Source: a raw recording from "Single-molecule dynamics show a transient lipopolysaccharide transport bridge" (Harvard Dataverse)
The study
The authors label one subunit of the LPS transport machine (LptA, B, C, D or E) with a dye and film single molecules by TIRF microscopy, which lights only the side of each cell next to the coverslip. By general knowledge, this machine carries LPS from the inner to the outer membrane. The bacteria are inferred to be live Escherichia coli.

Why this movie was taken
It is one of many recordings made to measure spot lifetimes. Grey is LptA, the periplasmic subunit; tag and dye are not given. Cells are untreated, no stimulus is recorded, and cell outlines are not shown. One panel: 150 frames, 0.50 s apart (0 to 74.8 s), the start of a 200 s recording. The view is a spot-rich 30.7 µm crop at 0.080 µm per pixel, smoothed, background-subtracted, with fixed contrast and no bleach or drift correction. Spots can also vanish by bleaching, blinking or leaving the lit zone; some may be dye on the glass. Brightness and spot counts cannot be compared between movies.

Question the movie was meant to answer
How long do individual LptA spots stay visible in untreated cells?

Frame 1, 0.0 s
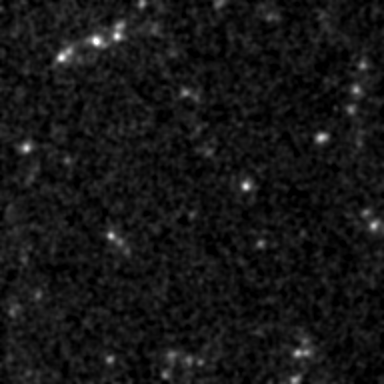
LptA is the periplasmic link in the machine that carries LPS to the cell surface. From other work, LptB2FG in the inner membrane burns ATP to extract LPS and pass it to LptC. LptA, probably as one or more copies joined end to end, bridges the periplasm to LptD/E, which inserts LPS into the outer leaflet. Free LptA is soluble and should diffuse fast enough to blur within an exposure, whereas LptA held in a bridge, or on either membrane partner, should stay put and give a compact spot. Spot lifetime therefore probes how long LptA stays held, although bleaching can cut it short.

At the start, roughly thirty LptA spots stand out, consistent with many molecules already being immobilised in untreated cells. Several line up in short rows of about 2 to 6 µm, as expected for sites spread along a rod-shaped cell or along cells end to end, though no outlines confirm this. Isolated spots, such as the two bright ones in the close-up, could be single sites in sparsely labelled cells or dye on the glass. The brighter spots may hold several LptA copies or lie nearer the coverslip. One frame cannot separate stable bridges from brief encounters; persistence will.

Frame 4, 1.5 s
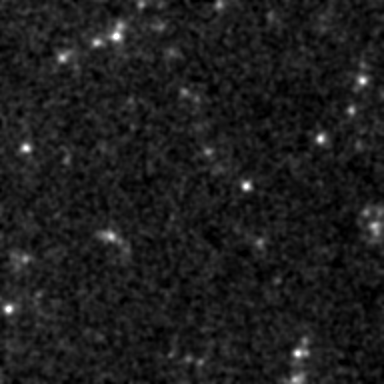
LptA is already sorting into long-held and briefly held molecules. Most bright spots, including the isolated ones, keep their positions for all 1.5 s, too long for freely diffusing protein, so these LptA copies are probably docked in bridges or on a membrane partner, though dye on the glass would look the same.

Others turn over. Near the lower edge, one LptA spot is lost within 0.5 s and another by 1.0 s, through release, bleaching or blinking. In the row at upper right, one spot gives way within 0.5 s to a brighter one about 0.9 µm away, which then stays put. This could be one LptA rebinding or a second being captured as the first is lost. At the left edge, a diffuse signal brightens and tightens into a compact spot by 1.5 s, as expected if mobile LptA became held, or moved into the lit zone. Haze beside some fixed spots is probably mobile LptA blurred within an exposure.

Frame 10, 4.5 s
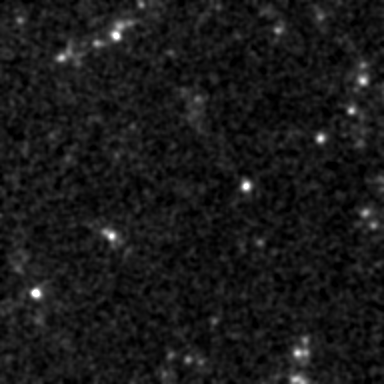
LptA is exchanging between mobile and held states, the clearest case being a likely capture near the lower left. A smear of LptA appears there at 2.0 s, and by 2.5 s a compact spot stands about 0.8 µm away and then stays put to 4.5 s. This fits a diffusing molecule docking on a bridge or membrane partner. A faint LptA had stood within about 0.3 µm of that place since the first frame, so the newcomer probably docked beside or onto an occupied site. The left-edge LptA captured by 1.5 s, about 2.6 µm away, overlaps with it in time, so it is a different LptA; it fades from 3.5 s and is gone by 4.5 s, a hold of about 3 s. The isolated spot at mid-left is also lost by 4.5 s. Unbinding or bleaching could explain either loss. Another LptA is compact near the lower left only at 4.0 s, a stop of under 1 s or a quick blink.

In the upper centre, LptA forms a spot at 3.5 to 4.0 s that gives way to haze at 4.5 s, which favours release over bleaching. Meanwhile the central isolated spot and much of the upper-left row persist, consistent with longer-held LptA, although dye on the glass remains possible for the isolated spot.

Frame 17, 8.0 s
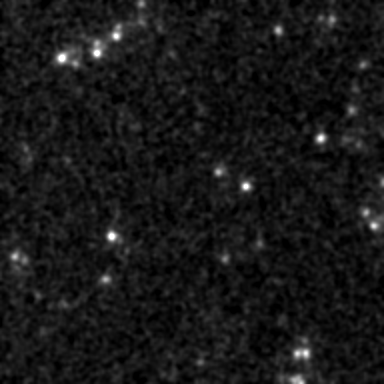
LptA keeps docking and leaving, and two likely captures stand out. About 2.5 µm from the central isolated spot, LptA arrives as haze at 5.5 s, tightens into a spot by 6.0 s and holds its place to 8.0 s. In the upper-left row, LptA haze at 7.0 s becomes a bright, fixed spot at 7.5 s. Haze sharpening into a spot fits a mobile LptA docking on a bridge or membrane partner, and is harder to explain by dye on the glass.

The lower-left LptA captured at 2.5 s drops sharply by 5.0 s, so that hold lasted about 2 s. It leaves behind the fainter LptA that has stood within about 0.3 µm since the start, so one copy left while a neighbour, perhaps in the same bridge or in one beside it, stayed held. A bright LptA at upper right, in place since 0.5 s, is lost by 5.5 s, through release or bleaching. At the left edge, LptA haze tightens into another compact spot by 8.0 s. The central spot persists at 8.0 s, so visible lifetimes already range from under a second to at least 8 s.

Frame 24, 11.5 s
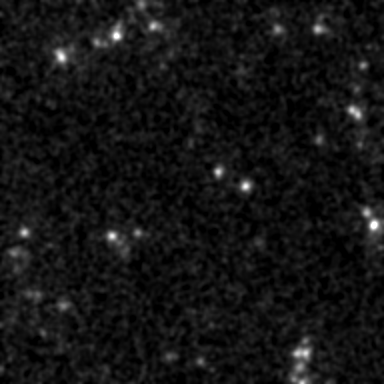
LptA exchanges along the upper-left row, where one held copy leaves, another docks and a third only dims. The LptA caught there at 7.5 s is gone by 9.0 s, a hold of about 1.5 s, as another settles at the far end of the row and stays to 11.5 s. At the left end, held LptA falls to about 60% of its brightness at 9.0 s while a second LptA stops about 1 µm away for two exposures, then recovers fully by 11.0 s. That site never empties, which fits loss and regain of one of several copies, blinking or movement out of the lit zone better than one LptA leaving and another taking its place.

Right of centre, a bright LptA drops between 10.0 and 11.0 s to a faint remainder, as if copies bleached or unbound one after another. Near the upper right edge, a second LptA appears about 0.6 µm from an existing one at 8.5 s and stays at least 3 s.

The LptA captured at 6.0 s near the centre has flickered but held for 5.5 s, and the central isolated spot still persists.

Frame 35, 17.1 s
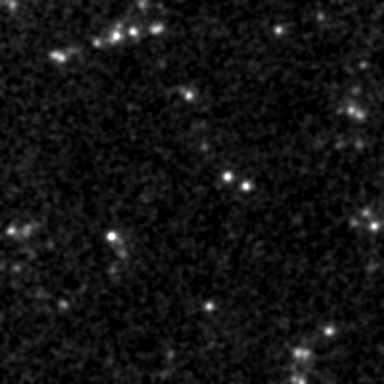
LptA sites empty and refill. At the right edge, a bright LptA fades by 12.6 s and its place is empty at 14.1 s. As it fades, an LptA stands about 0.8 µm away at 13.1 s for one exposure. LptA is back at the original position by 15.1 s and at full brightness by 15.6 s, while its neighbour persists. This fits a docking site that releases one LptA and catches another, or the same one again, though blinking remains possible.

Near the centre, the LptA captured at 6.0 s has left by 12.0 to 12.6 s, so that hold lasted about 6 s. By 15.6 s an LptA stands about 0.8 µm from the old position, probably at a separate site. Repeated captures here suggest a cell lies beneath, so the central spot, steady for 17 s, is somewhat less likely to be dye on glass.

New LptA also docks elsewhere. In the upper centre, haze at 13.6 s tightens into a spot held to 17.1 s. In the lower centre, an LptA settles by 15.1 s and stays. Another docks in the upper-left row by 12.6 s and stays at least 4.5 s, whereas the far-end LptA there keeps changing position by up to about 1 µm.

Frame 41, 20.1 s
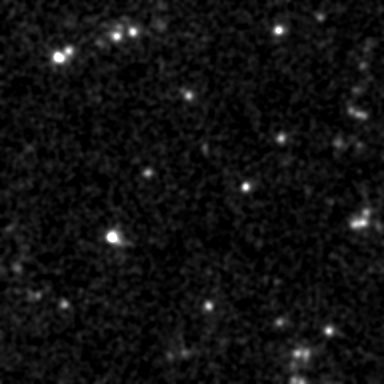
LptA holds range from a single exposure to seconds here, with new captures balancing some losses. Near the centre, the LptA that docked beside the central spot stays through 17.6 s and is gone by 18.1 s, while the central spot about 1.7 µm away persists. Below that pair, another LptA is bright only at 17.6 s, a stop of under 1 s or a quick blink.

At the left end of the upper-left row, haze beside the fixed spot tightens by 18.1 s into a second LptA about 1 µm away that stays to 20.1 s. At mid-left, a bright LptA brightens by about a third between 18.1 and 19.1 s as the haze beside it fades, probably because a mobile copy docked within the same unresolved spot, though movement nearer the coverslip could contribute.

At the right edge, the LptA that returned at 15.1 s dims at 18.1 s and leaves by 18.6 s, as a faint neighbour about 1.5 µm away strengthens. This could be one molecule rebinding or independent exchange. A compact left-edge LptA, held for about 3 s, is lost by 20.1 s without haze. Two isolated LptA spots, left and right of centre, appear at 19.1 and 20.1 s with no haze before them, so labelled material landing on the glass is as possible as capture in a sparsely labelled cell.

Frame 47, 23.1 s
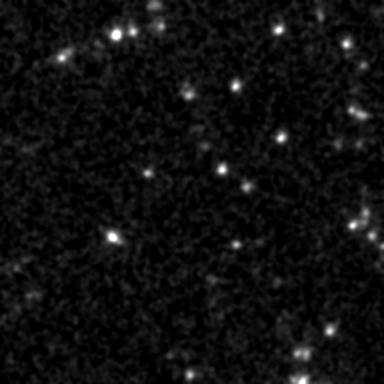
LptA is being captured at several new places while longer-held copies drop out. In the right-edge cluster, LptA arrives as haze at 21.1 s, tightens by 21.6 s and stays to 23.1 s, again the pattern expected of a mobile molecule docking. Another LptA, below the central spot, appears at 21.1 s and also holds for 2 s.

About 2.3 µm from the central spot, an LptA appears at 22.6 s and is at full brightness by 23.1 s. It stands about 0.3 µm from where the 6.0 s capture sat, farther than either spot wanders, so a neighbouring docking site is likelier than the same one. The central spot dims only at 23.1 s, after this neighbour has arrived, so the newcomer is probably a separate molecule. The dimming could be loss of one of several copies or a brief flicker.

LptA in the lower centre, held for about 7 s, is nearly gone by 22.6 s. At the left end of the upper-left row, held LptA loses about half of its brightness between 20.6 and 22.6 s and its centre shifts by about 0.3 µm, as expected if one of two unresolved copies left while the other stayed.

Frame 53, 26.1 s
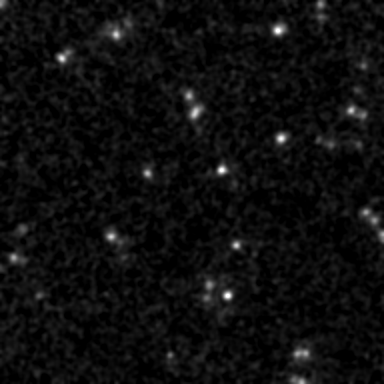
Mobile LptA replaces held LptA along the upper-left row. The bright spot there dissolves into haze spread along the row at 24.6 to 25.1 s, and LptA is back near the same position by 25.6 s. The haze favours release and recapture over bleaching or blinking. At mid-left, the LptA spot that brightened by 19.1 s drops sharply at 25.6 s as haze appears beside it, supporting the idea of several copies with one now leaving.

The central LptA ends its roughly 23 s hold by 23.6 s, flickering back within about 0.2 µm at 25.1 s only, so blinking or brief recapture is possible. Its neighbour stays for at least 3 s.

In the upper centre, faint haze gives way to a second LptA about 1.4 µm from the first by 25.6 s. In the lower centre, LptA stops at 25.1 s and smears at 25.6 s; a bright spot 1.5 µm away at 26.1 s may be the same molecule or another. Several other spots vanish without haze, leaving bleaching or release open.

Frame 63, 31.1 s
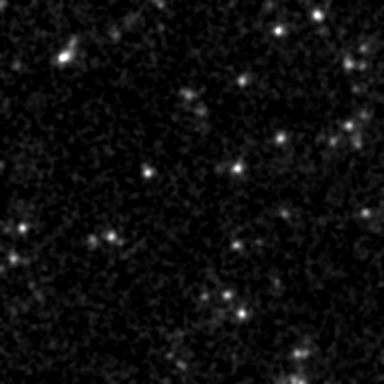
One LptA replaces another between neighbouring sites near the centre. The LptA held there for at least 7 s is still at full brightness at 30.1 s, when a faint signal appears about 1.3 µm away. At 30.6 s both are visible in the same exposure, the newcomer bright and the older one at half brightness, and by 31.1 s only haze remains at the old position. This overlap favours two separate LptA molecules over one that jumped, although a jump within the 30.6 s exposure could also leave a trace at both places. Another LptA about 1.7 µm off settles at 27.1 to 27.6 s and leaves by 28.1 s.

To the upper right of that pair, LptA haze at 28.6 s tightens into a spot by 29.1 s, another likely capture. In the upper centre, the second LptA largely leaves by 27.1 s as one stops briefly about 2 µm away, then smears. Mobile LptA again spreads along the upper-left row before its left end brightens at 31.1 s.

In the lower centre, the bright LptA seen at 26.1 s persists for 5 s while another docks about 1.8 µm away.

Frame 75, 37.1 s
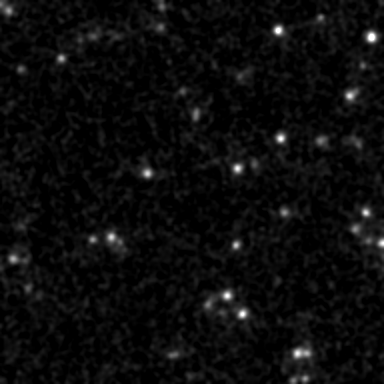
LptA turns over quickly at some sites while neighbouring copies stay put. Near the centre, the bright LptA seen at 31.1 s holds its place to 37.1 s. At 32.1 s a second LptA stands about 1.1 µm from it for one exposure, about 0.5 µm from the position that emptied earlier, so this looks like a brief stop near an old site.

Right of centre, LptA smears along a line of about 2 µm at 32.1 s. One copy on that line keeps the same position from 31.1 to 36.1 s, dimming at times and compact from 34.1 s, so it probably stayed held while mobile LptA passed around it. At 37.1 s it has gone and LptA sits about 1 µm away along the same line. Haze also spreads along the upper-left row as its left-end spot dims. This line-shaped haze suggests mobile LptA confined within a cell's periplasm.

In the lower centre, two LptA spots persist, the older for 11 s, and a third docks about 3 µm away at 33.6 s and holds for some 2 s. At upper right, one LptA held since 30.1 s is lost by 34.1 s without clear haze, leaving a fainter fixed neighbour, through release or bleaching, and a very bright one appears elsewhere by 37.1 s.

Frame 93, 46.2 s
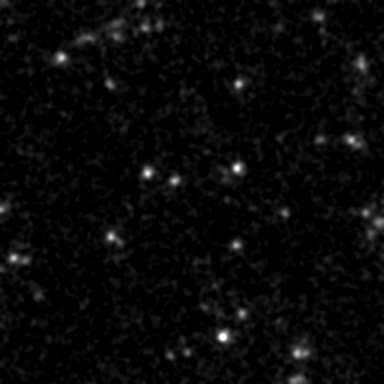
LptA keeps switching between mobile and held states, with two likely captures from haze. At right, LptA spreads along a line of about 5 µm at 41.7 s and along a second line at 42.7 s, then forms a bright spot by 44.2 s that stays to 46.2 s. The lines probably trace the periplasm of more than one cell. The spot looks elongated because a fainter LptA, held there all along, stands about 0.7 µm away.

At mid-left, held LptA is brightest at 40.2 to 40.7 s, when a smear is already visible about 2 to 2.7 µm away. The smear has become a compact spot by 41.2 s, stays to 45.2 s and is gone by 45.7 s. Because it appears while the held spot is still at its brightest, a separate LptA being caught is likelier than one copy moving across.

Right of centre, an LptA steady since 20.1 s falls between 41.7 and 42.7 s to about 30% of its brightness and stays at that level without clear haze, so partial bleaching is as likely as release. The very bright upper-right LptA fades to a faint remainder by 40.7 s. In the lower centre, one of the two spots is lost by 38.2 s, and a bright newcomer appears elsewhere by 44.7 s. The bright central LptA stays throughout these 9 s, so long holds persist alongside mobile LptA, which again spreads along the upper-left row.

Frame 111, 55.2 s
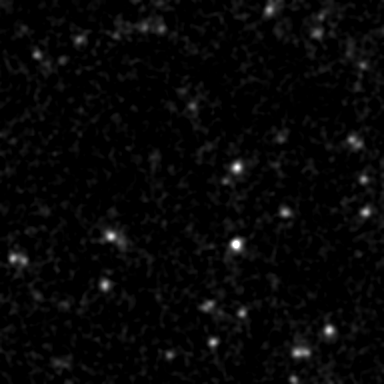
LptA probably gathers more than one copy at a held site. Below the central LptA, a steady spot brightens about 1.7-fold in one step between 48.2 and 48.7 s without shifting and stays bright to 55.2 s. This fits a second labelled LptA joining the same bridge or a second bridge too close to resolve, though movement nearer the coverslip is possible.

Elsewhere, an LptA appears at lower right at 51.7 s, within about 0.1 µm of where one stood from 17 to 24 s, and another docks at lower left by 49.7 s, both holding to 55.2 s. The lower-right place could be a docking site filled twice or one dye on the glass that blinked. At the right edge, haze at 50.7 s is followed at 52.2 s by an LptA about 0.7 µm from one that has been held there throughout. It is strong for one exposure and gone by 53.2 s, a brief stop. The bright LptA spots in the lower and upper centre are lost by 48.7 s, and the isolated one left of centre by 54.2 s after 35 s, through release or bleaching.

The central LptA has now persisted for about 24 s. Beside it, about 1.1 µm away, an LptA stands bright from 48.2 to 51.7 s, leaving a fainter one about 0.3 µm further off, so this region probably has at least two docking sites.

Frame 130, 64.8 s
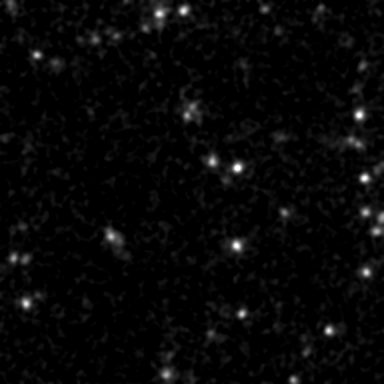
Held and mobile LptA coexist, and several new captures outlast the earlier brief stops. Beside the central LptA, now held for about 34 s, a second LptA appears faintly 2 µm away at 56.7 s, is bright by 57.2 s and stays to 64.8 s. Another docks at the upper right edge at 58.7 s and also holds, within about 0.1 µm of a place LptA occupied from 8.5 to about 17 s, so that docking site may have refilled.

Near the right edge below these, LptA is held from 56.2 to 57.7 s, then seen faintly about 0.8 µm along at 58.7 to 59.7 s and brightly at 60.2 s only, as if one molecule were moving between brief stops. Nothing remains there from 60.7 to 63.8 s. LptA is caught again within about 0.3 µm of the last stop by 64.3 s, perhaps another molecule. Near the right edge, LptA haze extends about 3 µm at 63.3 s beside two faint, persistent spots, then retracts, as expected of mobile LptA within a periplasm.

The spot that brightened by 48.7 s dims from about 62.8 s without moving, consistent with losing one of several copies. The lower-left LptA held since 49.7 s is lost by 57.7 s without clear haze, leaving bleaching or release open.

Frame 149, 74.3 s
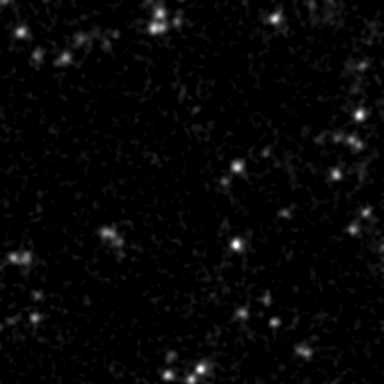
LptA finally leaves one of its longest-held sites. The mid-left spot, present since the first frame with one or more copies, falls in one or two steps between 65.8 and 66.8 s, leaving only a fainter LptA about 0.75 µm away. The site therefore stayed filled for about 66 s, and bleaching or release could have ended it. At 71.8 s a new LptA appears about 0.65 µm from the emptied position and stays, probably at a neighbouring site.

Near the right edge, a bright LptA drifts by about 0.4 µm as it fades between 67.8 and 68.8 s and is gone by 69.3 s. Moving before vanishing favours release over bleaching. By 69.8 s an LptA stands about 2.3 µm away and stays to 74.3 s. One molecule may have released and redocked, or a separate LptA was caught. In the right-hand line of LptA, haze at 66.3 s recurs as brighter, short-lived patches at 67.3 and 72.8 s, as expected of mobile LptA stopping briefly.

Of the central pair, one LptA dims at 72.8 s and is gone by 73.3 s after about 16 s, while the other stays. Below them, the spot I took to have lost a copy dims further, then gradually rebrightens by about 72 s without moving. Another copy may have joined, but blinking or movement nearer the coverslip now fits as well.

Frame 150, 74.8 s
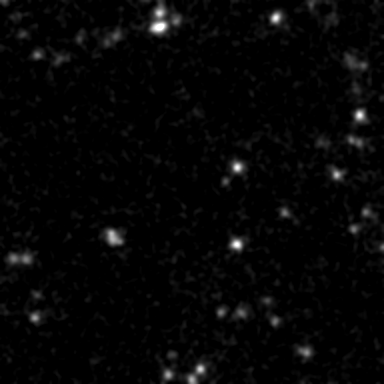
LptA reoccupies an emptied site in this last half-second, while most held copies stay where they are. At mid-left, LptA stands within about 0.1 µm of the position that was filled for 66 s and then emptied, and the LptA that sat about 0.6 µm away is no longer separate. It may have moved back along the cell or been joined by a newcomer. With only one exposure, a brief stop is as possible as a capture.

In the upper left, an LptA beside the row drops to a faint remainder and another in the row loosens into haze, while haze strengthens about 4 µm further along. Release into the periplasm could explain this, but bleaching or blinking could equally explain the sharp drop. At the opposite end of the row, two held copies brighten together, perhaps as another LptA joins them. In the lower centre, a compact LptA appears about 1.7 µm from an existing spot, again a capture or a brief stop.

The two bright LptA spots near the centre barely change, consistent with stable holding. Overall, visible LptA lifetimes in these untreated cells span under a second to tens of seconds, probably mixing brief encounters with longer-lived bridges. Bleaching shortens some lifetimes, and spots still present now have only a minimum lifetime in this excerpt.

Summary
LptA bridges the periplasm in the machine that carries LPS to the cell surface. From other work, LptB2FG uses ATP to push LPS through LptC and LptA to LptD/E, and LptA is the soluble link, with an unknown number of copies per bridge [PMC8727689]. Free LptA should blur while held LptA stays compact, so these untreated cells show LptA moving between mobile and held states.

About thirty LptA spots stood out at 0 s. Haze tightened into held spots at 2.5, 6.0 and 21.6 s, likely captures lasting about 2 s, about 6 s and at least 1.5 s. The upper-left row returned to haze at 24.6 to 25.1 s, probably release, then refilled. The central LptA stayed from 0 to 23.1 s, another nearby from 30.6 s to the end, and the mid-left site stayed filled from 0 to about 66 s. New captures offset losses, so bright spots stayed at roughly 22 to 29 per frame throughout. Over time, haze and brief stops traced rod-like lines a few µm long, as expected of periplasm.

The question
Partly. Individual LptA spots stay visible for under a second to tens of seconds. Linking bright spots frame to frame gave 251 visible periods: half ended within about 2.5 s, 28% lasted 1 s or less, and 19% lasted over 10 s. A replicate LptA recording gave a similar spread. Short stops include the losses by 0.5 and 1.0 s and the spot seen only at 17.6 s. Long holds include the central spot (23 s), its neighbour (30.6 to 74.8 s, at least 44 s) and the mid-left site (about 66 s, with more than one copy at times).

These are visible times, not binding times. Bleaching and blinking shorten them, refilling or several copies lengthen them, and 18% are cut off by the start or end. Dye on glass may lengthen the tail. Spots away from any mobile LptA lasted over 10 s about twice as often as those in the busiest places (28% against 14%), and several appeared without haze and then sat still for 30 to 50 s. An LptC recording with cell outlines shows a bright spot staying on bare glass for about a minute. Binding lifetimes need cell outlines, the full recording and a bleaching control.

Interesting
1. LptA returned to the same places: the right edge (empty at 14.1 s, refilled by 15.1 s), a site beside the central spot (15.6 to 17.6 s and again 47.7 to 51.7 s, within about 0.1 µm), and mid-left (empty from about 66 s, occupied at 74.8 s). The docking partner may outlast each LptA. Moderately sure; blinking is the rival. Test: label LptD and LptA in different dyes and ask whether returns coincide with LptD.

2. Held spots gained and lost brightness in place. Mid-left rose by about a third at 18.1 to 19.1 s as haze beside it faded, then fell by nearly half at 25.6 s as haze reappeared. The spot below the central LptA rose about 1.7-fold at 48.7 s, then dimmed and rebrightened gradually. Bridges may gain and lose LptA copies, or two bridges may lie too close to resolve. Low confidence, since movement in the lit zone or blinking also fits, especially for the gradual changes. Test: compare brightness steps with a single-dye standard and with an LptA mutant that cannot self-associate.

3. Held LptA hardly moved sideways: the LptA near the centre stayed within about 0.1 µm for 44 s. Anchoring to slow outer-membrane LptD could explain this. In other work, E. coli outer-membrane proteins have restricted lateral mobility, and an inner-membrane complex coupled to them across the periplasm becomes restricted too [PMC5852019]. Moderately sure, except for dye on glass. Test: compare LptA motion with LptD and LptB, and film unlabelled cells with dye.

